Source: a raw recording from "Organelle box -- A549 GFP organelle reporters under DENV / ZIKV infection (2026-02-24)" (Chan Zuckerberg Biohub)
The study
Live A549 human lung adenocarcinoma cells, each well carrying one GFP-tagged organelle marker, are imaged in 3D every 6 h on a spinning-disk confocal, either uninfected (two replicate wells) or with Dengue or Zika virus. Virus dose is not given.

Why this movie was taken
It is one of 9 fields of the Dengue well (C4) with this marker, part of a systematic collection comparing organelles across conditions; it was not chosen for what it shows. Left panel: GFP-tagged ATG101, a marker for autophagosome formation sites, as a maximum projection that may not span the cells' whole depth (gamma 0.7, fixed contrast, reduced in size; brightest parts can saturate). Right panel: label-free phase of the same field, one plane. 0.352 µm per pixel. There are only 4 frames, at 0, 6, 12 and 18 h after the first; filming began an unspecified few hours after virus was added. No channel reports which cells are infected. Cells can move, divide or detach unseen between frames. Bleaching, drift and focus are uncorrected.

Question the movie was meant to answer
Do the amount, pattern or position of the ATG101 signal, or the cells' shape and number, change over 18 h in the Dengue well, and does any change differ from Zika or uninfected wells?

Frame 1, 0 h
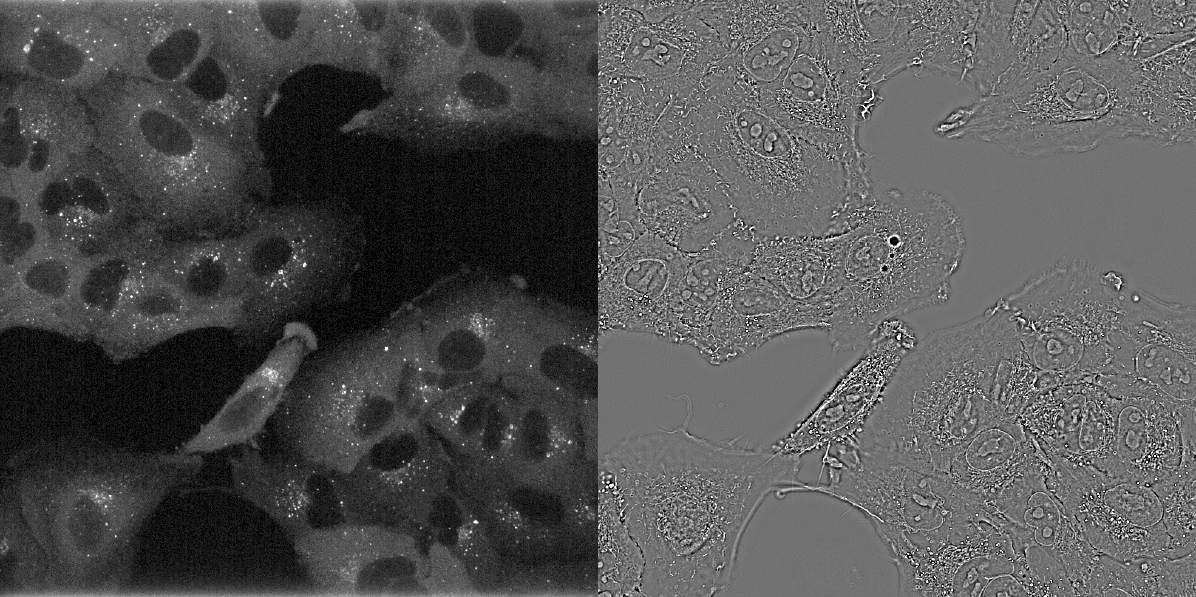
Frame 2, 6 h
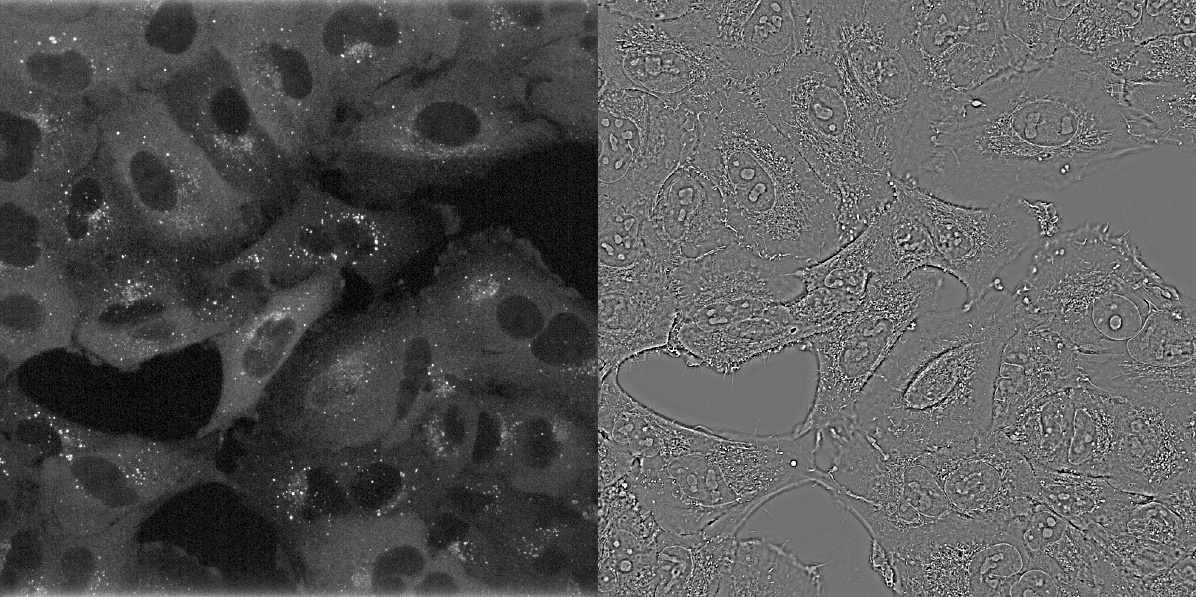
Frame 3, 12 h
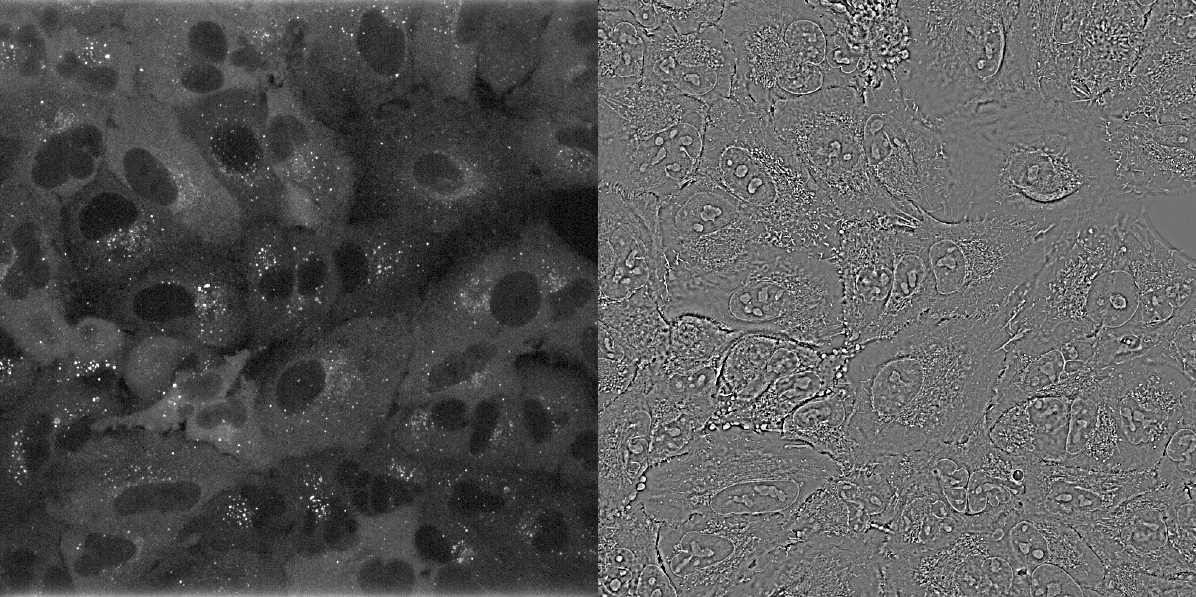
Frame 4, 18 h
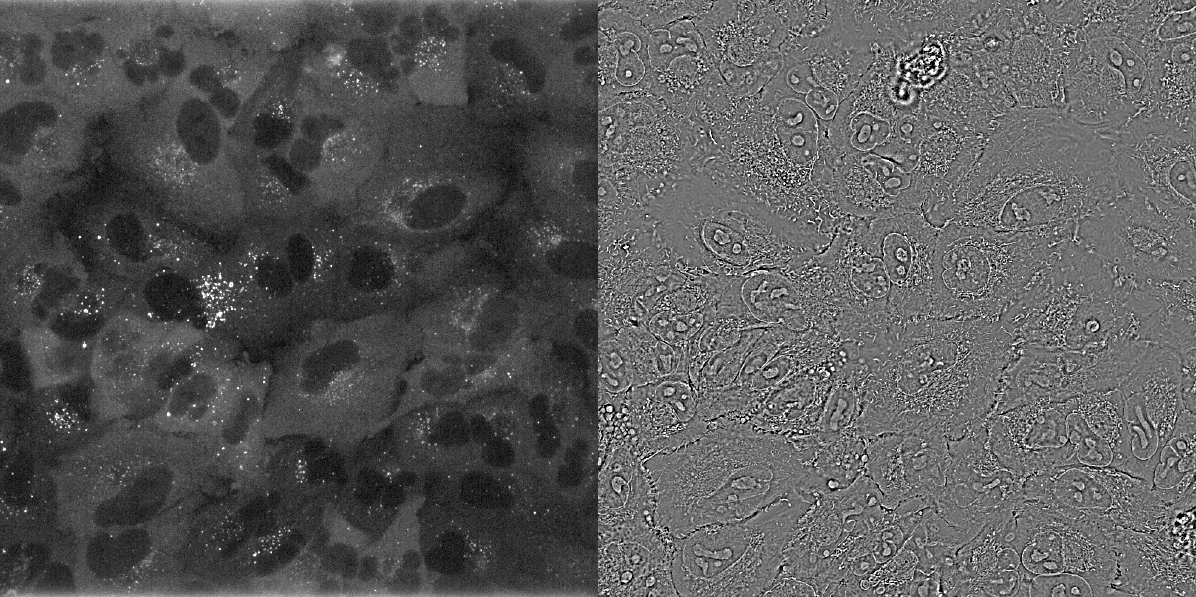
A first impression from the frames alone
One cell builds an outsized juxtanuclear ATG101 cluster while its cytosolic pool stays dim. Seen: this probable same cell holds a modest juxtanuclear cluster at 12 h. At 18 h it holds a dense field of separate bright puncta, with about three times the signal (a minimum because of saturation). Its neighbours keep modest puncta. Established: ULK1-complex puncta at initiation sites normally turn over within minutes, so a cluster on the same side of the nucleus at two frames 6 h apart is either continually renewed or made of persistent bodies. Inference: candidates are stalled initiation, tagged protein held on lysosomes or in aggregates, or a local response around damaged or virus-remodelled membrane. One cell without an infection reporter cannot separate these. The cluster also lies near the boundary with the paired cell, so its ownership is not fully certain.

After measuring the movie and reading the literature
One cell builds an unusually large ATG101 cluster
In what is probably one cell of a dengue-treated well, a modest cluster of autophagy-protein dots beside the nucleus became about three times brighter within 6 hours, about twice as bright as any other cluster measured, but the film cannot show whether virus, stress or the tag itself caused it.

ATG101 belongs to the ULK1 complex, which starts autophagosomes. In this A549 line most cells, uninfected ones included, carry a modest group of ATG101 puncta beside the nucleus. The first reader picked out one outsized cluster in the Dengue well at 18 h.

No test of cause can be run here: there is no infection marker, lysosomal marker, empty channel, raw stack or fast imaging. What can be tested is size and rarity. One of 750 cluster measurements in 24 frames of six movies exceeds 150 units, and none of the 20 frames of the five comparison movies does. The cluster scores 233; the next are 117 in a Zika field and 111 in an uninfected field. Between 12 and 18 h its signal rose about threefold, 2.6- to 3.3-fold depending on background, with saturation making this a minimum. Puncta signal elsewhere in the frame was flat (1931.5 and 1925.3), so gain or a general focus change did not produce it. The maximum projection may miss depth, and compressed, gamma-scaled frames hide the brightest values; a local change in depth cannot be fully excluded.

Several measurements limit the reading. Peaks doubled, but connected spots did not (23 and 25), so brighter and denser is secure and more numerous is not. Cytosol readings are mixed: dim at both times, with a slight fall on the cluster side in the wider ring, so depletion is unresolved. The nucleus grew, gained a lobe and changed its nucleoli, and the border with the paired cell is no longer clear at 18 h. Identity and ownership are probable, supported by position and by the paired nuclei keeping their own modest puncta.

I favour accumulation of the tagged protein on bodies in the usual perinuclear zone: stalled sites, lysosomal retention or aggregates, about 55% together and inferred. A Dengue response is possible: Dengue increases LC3 puncta in A549 (PMC8540618), and flaviviruses gather ER beside the nucleus (PMC10754076). But the size match is worthless, since the ordinary 12 h cluster fits too, and no second cell shows it. ATG13 puncta come and go in live imaging (PMC8143212), so two frames cannot separate renewal from persistence.

The record has no paper. Few, openly licensed searches found no ATG101 imaging in Dengue infection. What is new is one cell's event without a mechanism. The raw stack, an empty channel, a census of all 35 fields and staining for viral antigen, LAMP1, LC3 and FIP200 would decide it.

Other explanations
1. Dengue-driven response at perinuclear replication membranes, about 12%. For: Dengue well, late frame, perinuclear place. The 18 h footprint (hull 252 µm²) fits the 50-300 µm² reported for flavivirus main replication compartments, but so does the ordinary 12 h cluster (170 µm²), so size does not discriminate. Against: 1 cell, 0 in the other Dengue field, separate dots, no infection readout.
2. Burst of genuine, renewed initiation, about 13%. For: puncta resemble others; cytosol beside the cluster may have fallen slightly. Untested without minute-scale imaging.
3. Autofluorescent lysosomes, lipofuscin or engulfed debris, about 12%. For: no empty channel; disturbed bright cells lie below at 12 h. Against: no dense or refractile body in phase under the cluster.
4. Overlap, mistaken identity or local focus change, about 8%. For: border unclear and nucleus changed at 18 h; the projection may not span full depth. Against: the paired nuclei keep their own modest puncta, two median clusters (34 each) do not make 233, and the rest of the field is flat.

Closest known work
Nearest opened: PMC8540618 (passages): Dengue-2 in A549 (36 h, MOI 10) increases LC3 puncta and autophagic vesicles, with viral proteins colocalising with LC3. Same: cell line and pathway. Differs: fixed cells, LC3 not ATG101, infection verified, no single-cell time course.
PMC10754076 (opened, passages): flaviviruses gather ER in perinuclear compartments of 50-300 µm², rising from 16 h after infection. Same: place. Differs: ER marker; ATG101 not mentioned in the passages read.
PMC8143212 (opened, passages): GFP-ATG13 puncta, the partner of ATG101, form and disappear; repeated accumulation in mitophagy. Same: same complex, live. Differs: starvation or ivermectin, shorter intervals.
PMC12187132, PMC11339336, PMC12637519: not opened (openings); ULK1-complex assembly and recruitment, no infection.
Left as new: only one ATG101-tagged cell whose cluster tripled in 6 h; no mechanism.

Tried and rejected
- Global focus, gain or bleaching change: rejected; signal and spots outside the disc flat.
- My earlier statement that cytosol is not depleted: withdrawn. Sectors are mixed, with a slight fall on the cluster side at 4-20 px, and the lower ones are contaminated by a neighbour.
- 'More puncta': kept only as possible; peaks doubled but connected spots did not.
- Size match to replication compartments: rejected as evidence; both frames fit.
- 'Dim cells have stronger clusters': Spearman 0.08 with local background, weakly opposite.
- Sum of two ordinary clusters: rejected on magnitude and position.
- Phase-visible vacuole or debris at the cluster: none seen.
- A check returned nothing and was rerun as; a check failed.

